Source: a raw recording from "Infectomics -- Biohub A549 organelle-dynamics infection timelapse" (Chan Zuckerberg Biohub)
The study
Live A549 human lung adenocarcinoma cells with fluorescent reporters are imaged in 3D over time on Mantis, a combined label-free and light-sheet microscope. Three conditions were filmed with this marker, 81 fields each: uninfected, dengue virus at MOI 5, and Zika virus at MOI 5.

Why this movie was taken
It is one of many fields in the dengue well, collected as an organelle-dynamics infection timelapse and not chosen for what it shows. Left: fluorescence, green = CAAX-mScarlet (plasma membrane), magenta = H2B-IFP (nucleus). Right: label-free phase of the same field, one plane. 11 frames, 120 min apart, from 5 h to 25 h after infection (taking the archive's 'hours post perturbation' as the first frame); 0.260 µm per pixel. Fluorescence is a projection that may not span the full cell depth, shown with gamma 0.7 and fixed contrast; the brightest parts can saturate. Bleaching, drift and focus are uncorrected. No channel reports which cells are infected. Fields of one well can overlap, so they are not independent replicates. With 2 h between frames, fast events are missed and cells may be hard to follow.

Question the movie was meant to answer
What, if anything, changes in the shape, membrane, nuclei and number of cells over this period in a dengue-exposed well, and does it differ from uninfected and Zika wells?

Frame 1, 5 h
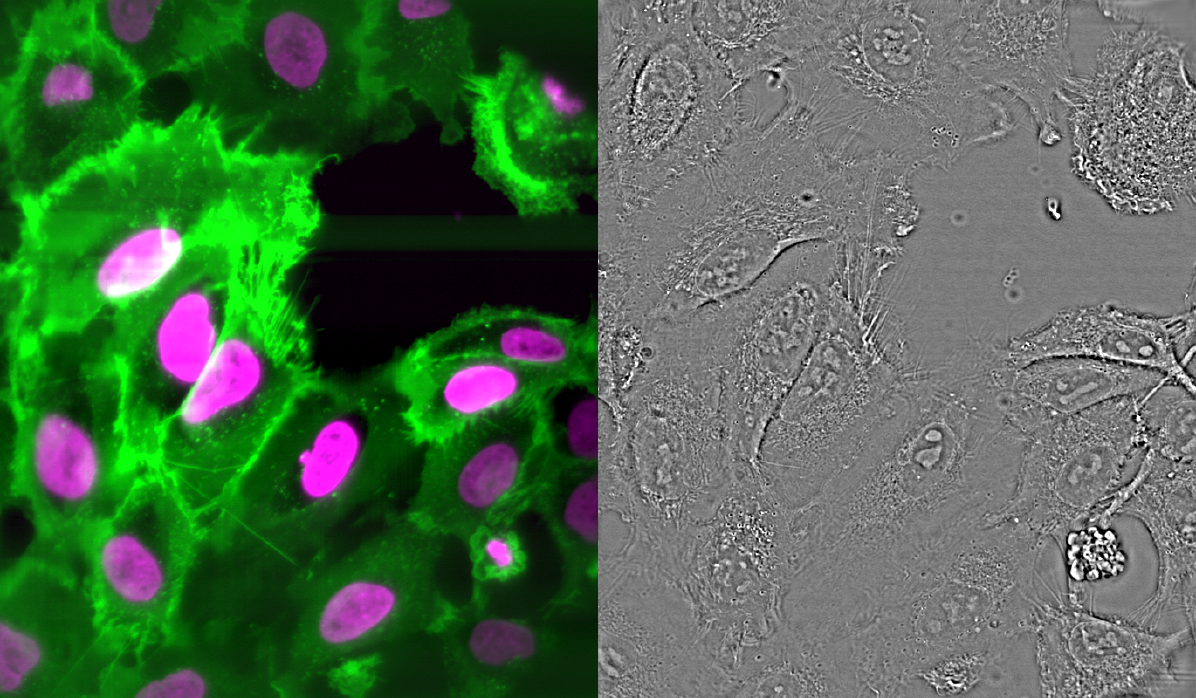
These A549 cells are lung epithelial-like tumour cells that spread by actin-driven protrusion, form loose contacts and divide about once a day in culture. CAAX-mScarlet, anchored by its lipid tail to the inner leaflet, outlines the plasma membrane and probably some endosomes; H2B-IFP reports chromatin. Dengue virus enters by endocytosis, fuses from endosomes and replicates its RNA on remodelled ER, so its factories lie outside both labels. From other work, 5 h is early, around initial translation and replication, with most progeny released later. The experiment asks whether that hidden cycle eventually alters shape, chromatin, division or survival.

For now, the population looks mostly healthy. Cells form a broad, flat sheet around a cell-free gap, and those at its border carry spiky, membrane-rich edges, probably filopodia and retraction fibres, showing active adhesion. Most nuclei are smooth interphase ovals with clear nucleoli in phase; their differing H2B brightness probably reflects uneven reporter expression. One nucleus carries a small bud, a defect common in tumour lines. One cell has already collapsed into a cluster of blebs around compact chromatin, consistent with apoptosis. A cell across the gap has a ruffled margin and small, irregular chromatin, which could mean mitosis or damage. Neither can be attributed to dengue without an infection marker.

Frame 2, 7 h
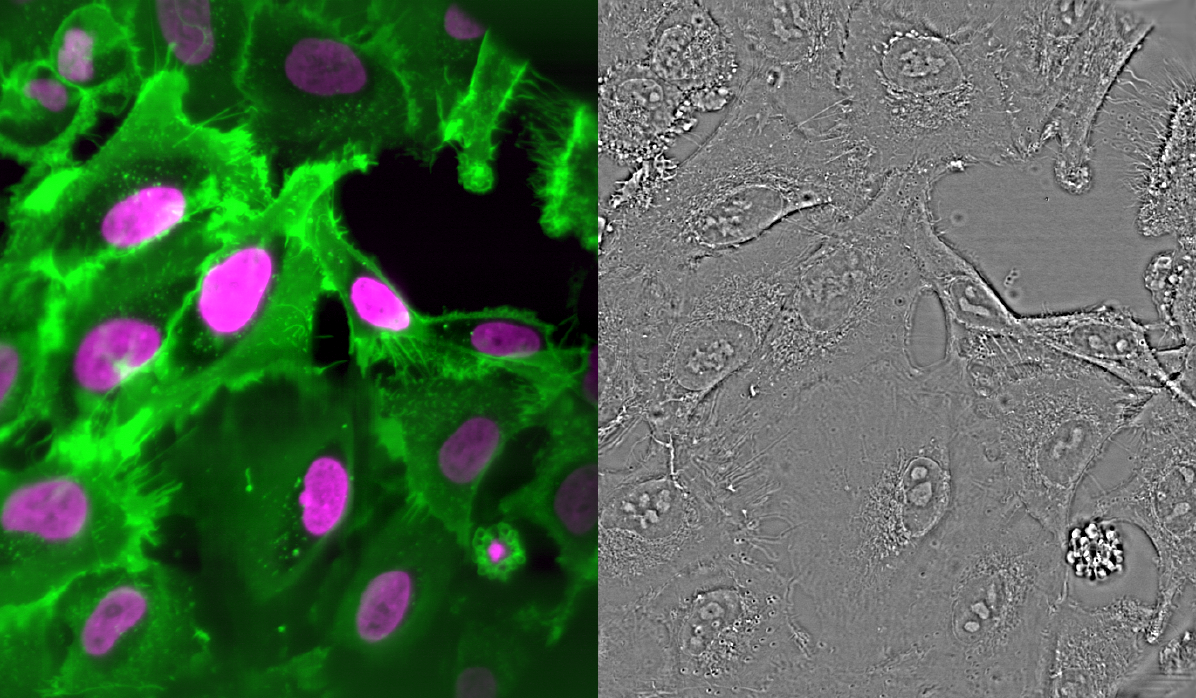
The sheet is rearranging by migration. The bright-nucleus cell beyond the gap has apparently stretched along its edge to meet the opposite sheet, becoming elongated with a thick taut margin; the two adjacent cells facing it have moved apart, one extending a membrane-rich arm toward the junction. Their contact encloses a small bare hole, so the gap is being bridged, probably by actin protrusion followed by actomyosin contraction. The ruffled cell has largely left the field, taking its ambiguous chromatin with it, and a bulb-tipped process now hangs into the gap, probably a retracting tail.

In the upper-left corner, two compact neighbouring cells with small nuclei occupy the place of one patchy-nucleus cell. They are probably daughters of a division missed between frames, though migration could also pair them. The blebbed cell's chromatin has condensed further, supporting apoptosis, and no clear new death appears. Migration, and probably division, therefore continue at 7 h, with no change attributable to dengue.

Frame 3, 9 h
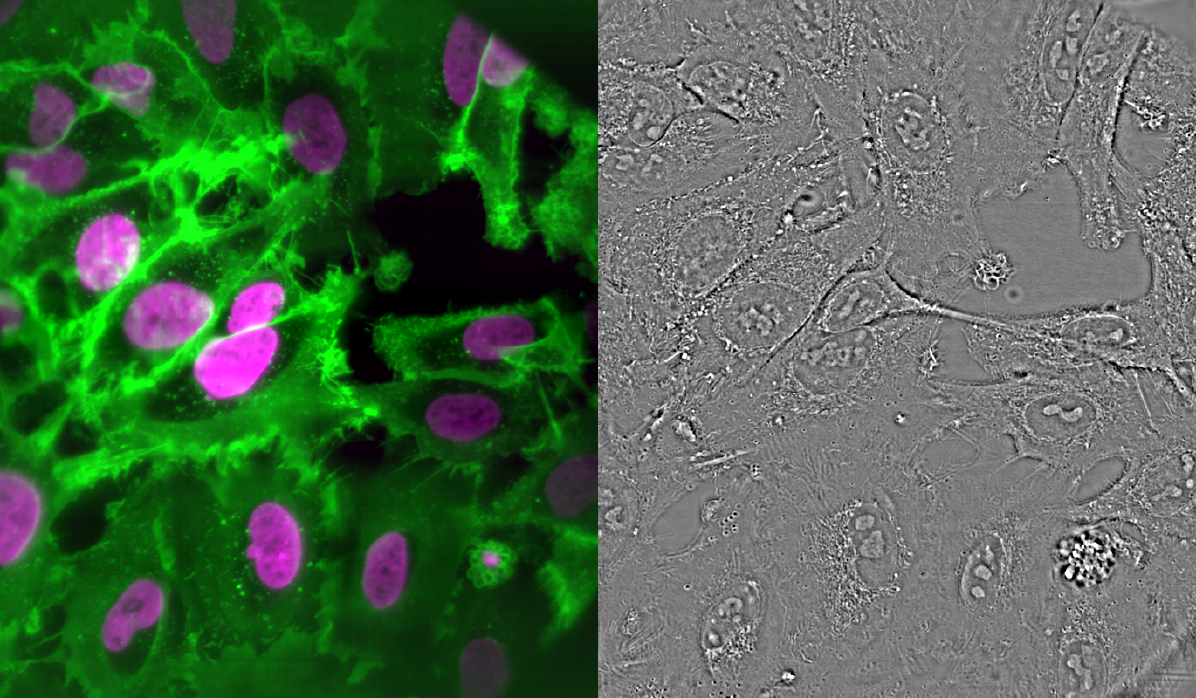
The gap-edge cell is pulling back from its bridge and moving into the sheet. Its H2B-bright nucleus has apparently travelled about 32 µm and now presses against the larger bright nucleus, with a membrane-rich border between them. This resembles fresh daughters, but both frames contain two bright nuclei, and phase shows a taut strand still tying the relocated cell to its former partner across the gap, so migration fits better. Rear adhesions probably hold while actomyosin draws the body and nucleus forward, stretching a tether. Bare substrate beneath it shows that the bridging seen at 7 h has not sealed the gap.

The probable daughters in the upper-left corner now appear flatter with larger nuclei, as expected of respreading after mitosis, although crowding makes their identities uncertain. A blebbed body without detectable H2B has appeared in the gap, probably an apoptotic fragment that drifted in; the earlier apoptotic cell keeps its compact chromatin. Motility remains strong, and nothing here is specific to dengue.

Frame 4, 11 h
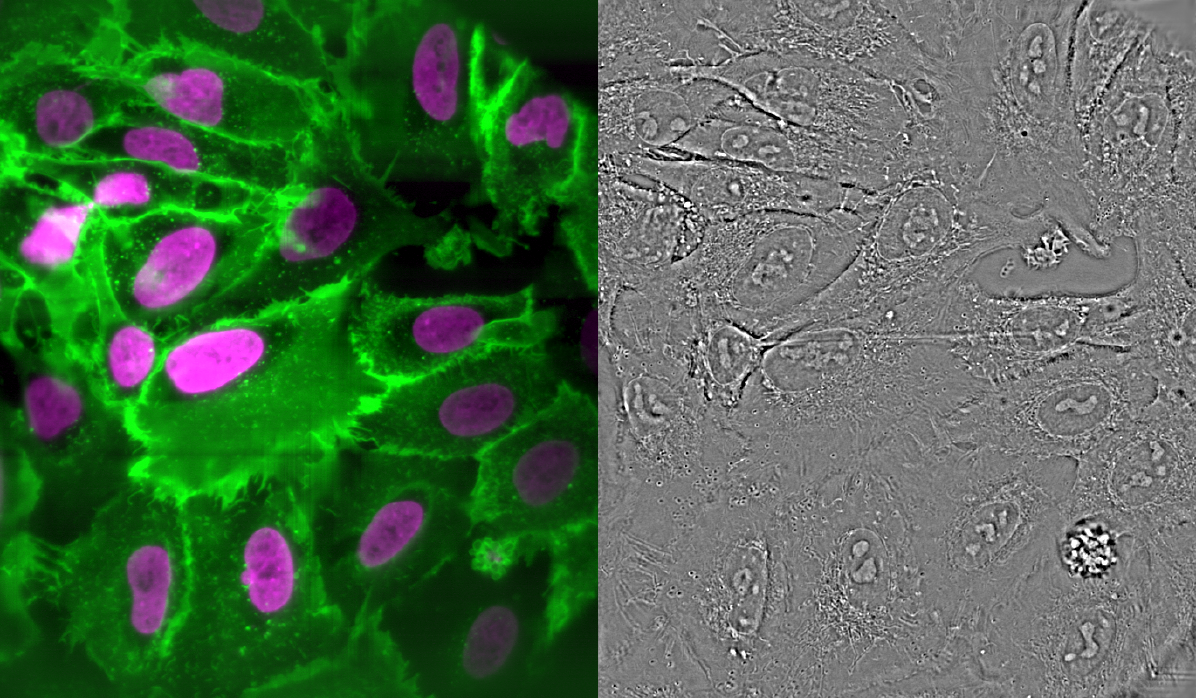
The relocated cell keeps migrating and now lies on the far side of its brightest-nucleus neighbour, as a compact body roughly 35 µm further on. In phase, a thin straight strand still links it across that neighbour to its former partner, so the tether has lengthened rather than broken, supporting migration over sister cells. The brightest-nucleus cell has flattened into a broad lamella with a ruffled, spiky margin, which probably reflects actin-driven spreading. Phase also shows thin lamellae narrowing the gap from above, as a nearby nucleus shifts toward it.

In the upper left, a bright nucleus has apparently been replaced by two smaller bright ones whose cells meet at a membrane-rich point, probably daughters with a midbody. Mitosis itself fell between frames.

The apoptotic cell's H2B has nearly faded from view while its bleb cluster persists in phase, suggesting late chromatin breakdown, unless the chromatin is leaving the imaged depth. At 11 h, spreading and probably division continue, with no change attributable to dengue.

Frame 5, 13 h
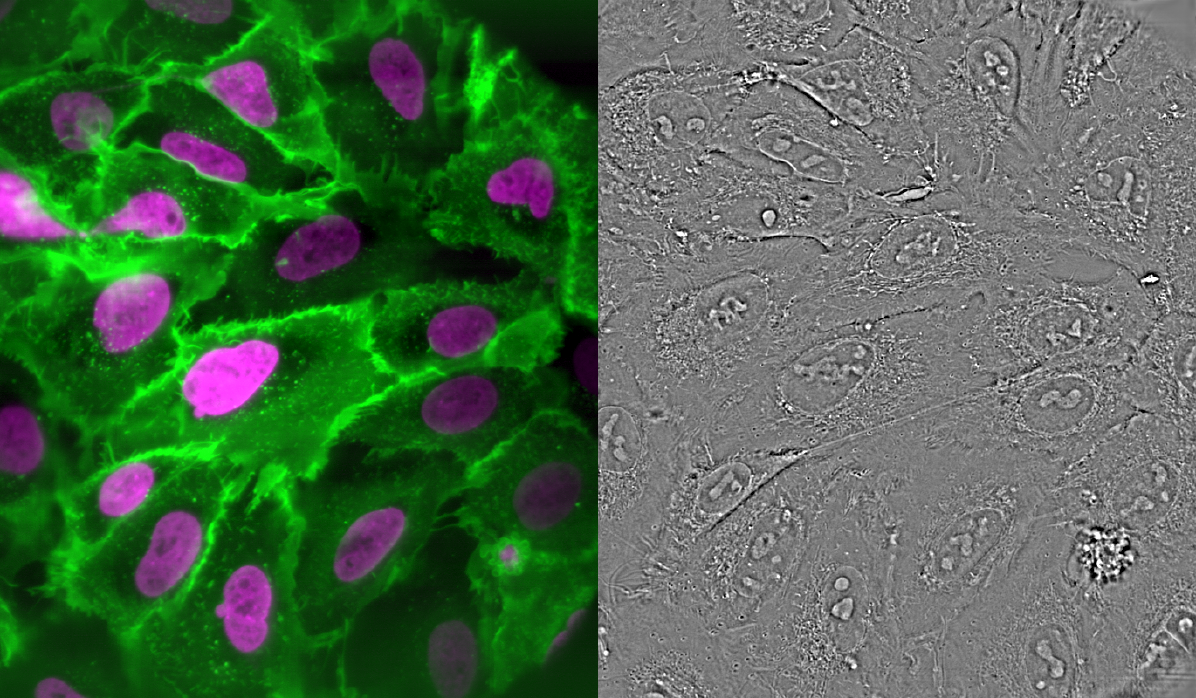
The probable daughters in the upper left are moving apart while apparently still joined by chromatin. Their nuclei, rounded and polygonal at 11 h, are now teardrops whose H2B tapers from both sides to the same membrane-rich point. This strengthens the case for sisters and suggests a chromatin bridge: unresolved or fused chromosomes probably pull on both nuclear envelopes as the cells crawl away. Such errors are common in tumour lines and need not involve dengue.

The relocated cell has migrated roughly another 35 µm past the brightest-nucleus cell, and its thin strand has swung round with it, still running toward the former partner. The brightest-nucleus cell has withdrawn much of its lower lamella, and its nucleus shows a small new bud. Neighbouring lamellae have nearly closed the gap, leaving a small remnant.

Compact H2B is bright again in the apoptotic cell, so its fading at 11 h was probably a change of imaged depth, not chromatin breakdown. No new death appears.

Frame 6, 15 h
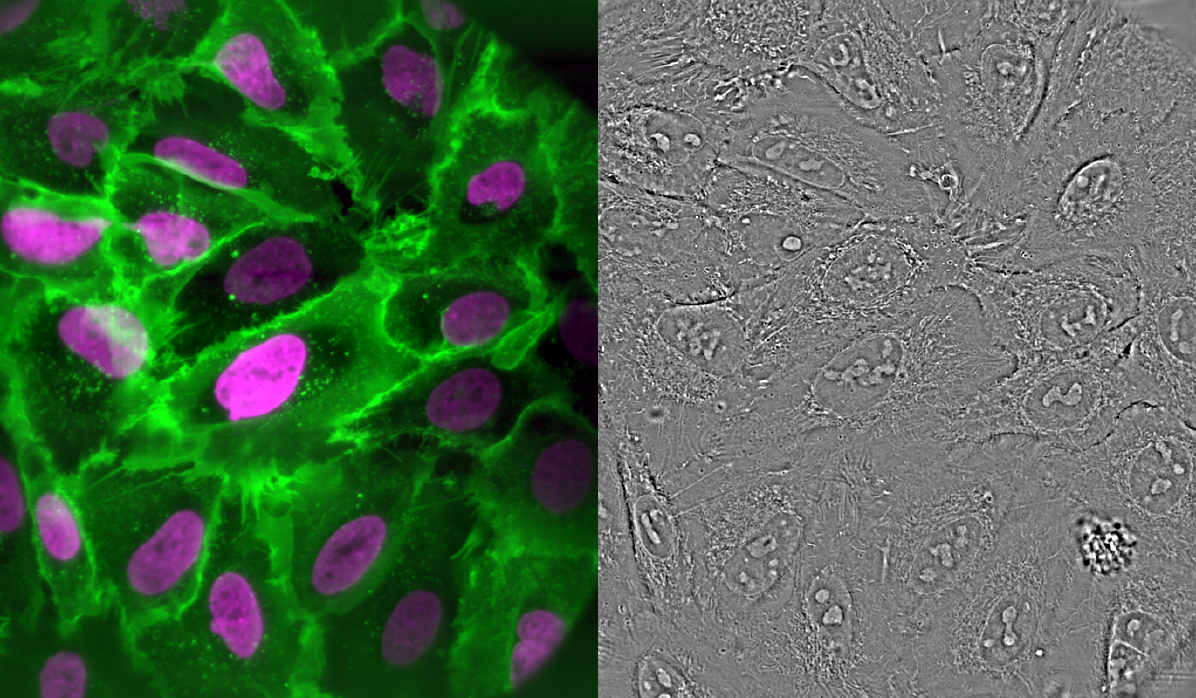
The probable sisters still reach toward each other through one contact, but their nuclei are relaxing. Each has rounded from a teardrop, leaving short H2B tails that point into the same membrane-rich contact, while the distance between them stays near 31 µm. Across about 2 µm inside that contact, H2B falls to background, so the chromatin bridge is now either too thin to detect or has parted. The tails still favour a bridge between sisters; pulling has probably eased, or the bridge has yielded.

The relocated cell has crawled about 20 µm further and become slender. Its long strand can no longer be traced to its former partner, only short fibres remain near it, so the tether probably detached or retracted. The brightest nucleus keeps its small bud.

Lamellae have covered the old gap remnant, but a small bare hole now lies nearby among curled, spiky membrane, probably where a neighbouring edge retracted. A neighbour's membrane overlaps half of one nucleus, suggesting cells sliding over each other.

The apoptotic body persists in phase, though its H2B is now undetectable, probably from depth. No new death is visible, and nothing distinguishes dengue at 15 h.

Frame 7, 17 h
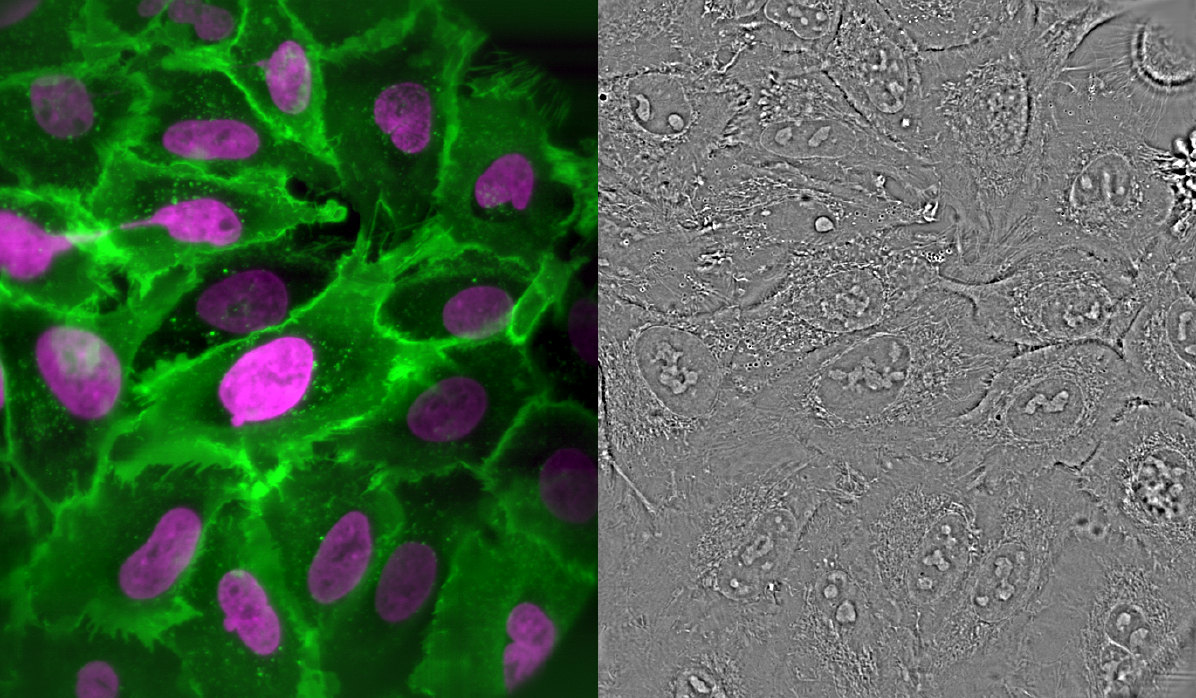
The probable sisters are crawling apart again, and chromatin is being drawn out between them. The nuclei are now over 40 µm apart, up from about 31 µm, and each has a long H2B tail toward the membrane-rich contact. The narrow stretch between them has roughly doubled, to about 22 µm, with H2B dropping almost to background at one point, so the bridge is very thin or already parted there. The cell nearer the bare hole has elongated toward it, so migration probably supplies the force. In other cells, such bridges can persist for hours before breaking and leave DNA damage.

Elsewhere, division is starting. One nucleus toward the upper right has turned granular in H2B and lost clear nucleoli in phase, consistent with prophase. In the far corner, phase shows a rounded cell ringed by retraction fibres, probably mitotic.

The slender migrating cell has probably left the field. The apoptotic body has left its old place; a similar cluster lies over a border neighbour's nucleus about 20 µm away, probably that body adrift, and another blebbed body sits higher on the border. Nothing is attributable to dengue.

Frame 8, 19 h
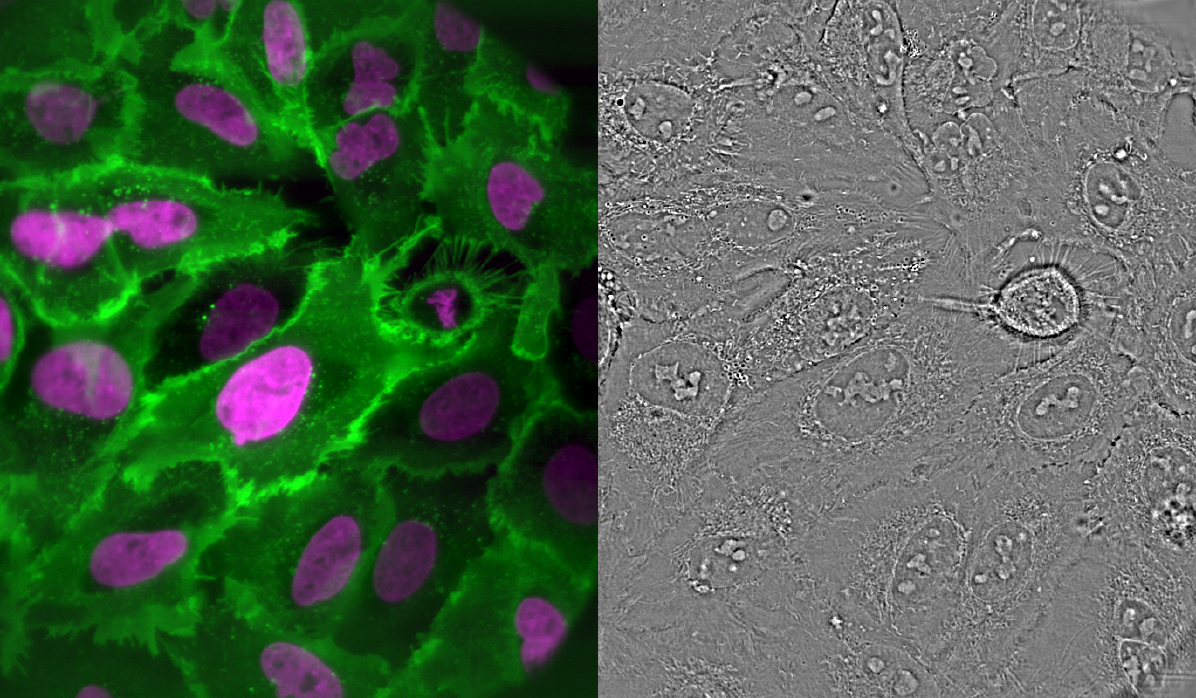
A neighbour of the budded, brightest-nucleus cell has entered mitosis, the first seen here with a rounded body and fully condensed H2B. At 17 h it was flat with an oval nucleus and clear nucleoli; now its H2B is a small irregular mass, probably prometaphase or metaphase, and radiating retraction fibres hold it to its old footprint. The organised fibres and lack of blebbing argue against apoptosis.

The probable sisters have reversed. Their nuclei are about 25 µm apart, down from over 40, and a broad H2B neck now joins them. The dense membrane contact has gone and one outer outline seems to surround both, but one thin CAAX line still runs from the neck and another crosses one nucleus, so a border may remain. A chromatin bridge may have blocked abscission, letting cytokinesis regress toward one binucleate cell, though overlapping cells could look similar.

Higher up, two lobed nuclei with nucleoli and a membrane border lie where the granular nucleus was, probably its new daughters. Cells still enter and finish mitosis at 19 h, but their infection status is unknown.

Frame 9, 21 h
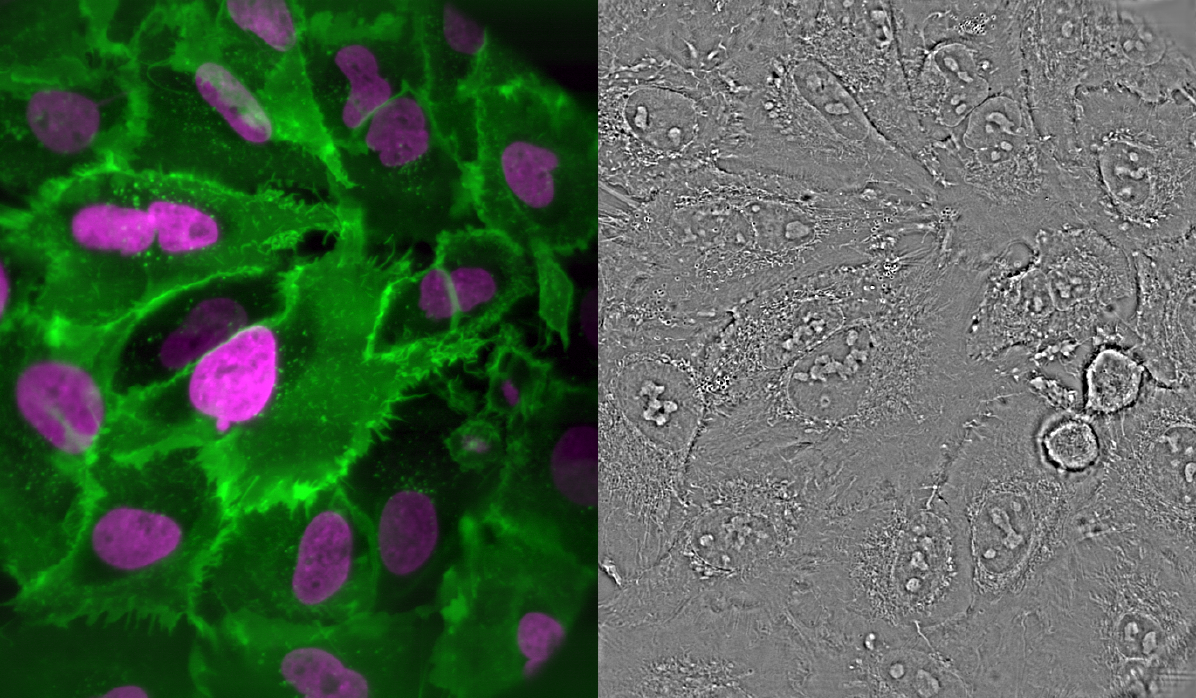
Two neighbouring cells have divided beside the budded, brightest-nucleus cell. The cell in mitosis at 19 h has become a flattened pair: two nuclei about 5 µm from its old chromatin mass, with a membrane line between them. Below them, the cell with the oval nucleus has rounded and split into two compact cells, their small H2B masses equal in signal, about 16 µm apart and centred about 9 µm from where that nucleus lay. Paired, equal chromatin and smooth phase outlines fit telophase and argue against apoptosis. Rapid passage from a flat interphase cell to paired daughters fits a mitosis completed within about two hours.

The bridged nuclei have closed from about 25 to 18 µm, meeting at a notch within one outline, and the membrane lines seen at 19 h are gone. This strengthens failed abscission and a binucleate cell.

The brightest-nucleus cell has fanned a broad, spiky lamella toward the dividing cells, probably by actin-driven spreading; its bud persists. Nothing yet identifies a dengue effect.

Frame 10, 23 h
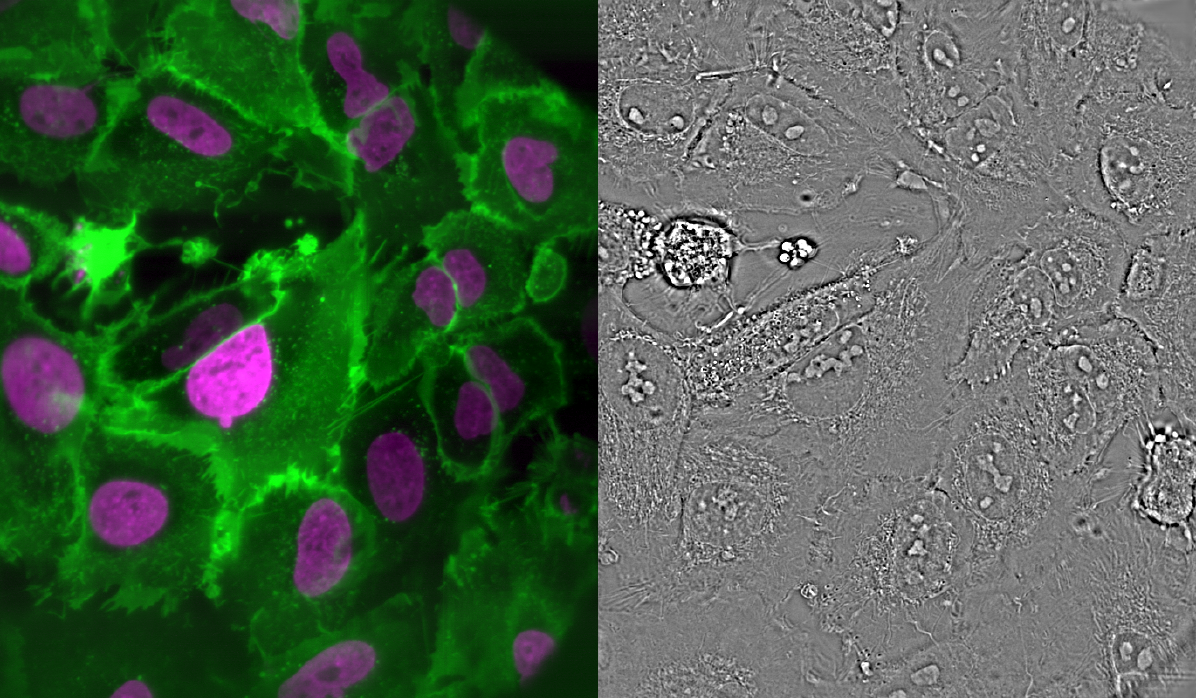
The bridged, apparently binucleate cell has died, probably by apoptosis. Its paired nuclei are gone, and near their site a contracted, membrane-dense body about 15 µm across has only small H2B fragments at its edge. Phase shows a granular, blebbing surface, and strands end in vesicle clusters across the area the cell had covered. Caspases probably drove actomyosin contraction and chromatin breakup while adhesions held the strands. Scattered chromatin and blebs argue against mitotic rounding. Damage from the chromatin bridge and failed abscission could have triggered death, since A549 retains wild-type p53, but dengue could also contribute; this field cannot separate them.

The two telophase cells of 21 h have flattened into a pair with smooth nuclei and a shared membrane border, and the earlier pair lies beside them, so two divisions are complete. At the far border, where a dim oval nucleus lay at 21 h, a rounded cell with radiating fibres holds two small, separate chromatin masses. It is probably a third division in anaphase or telophase, although its bubbled margin leaves death possible.

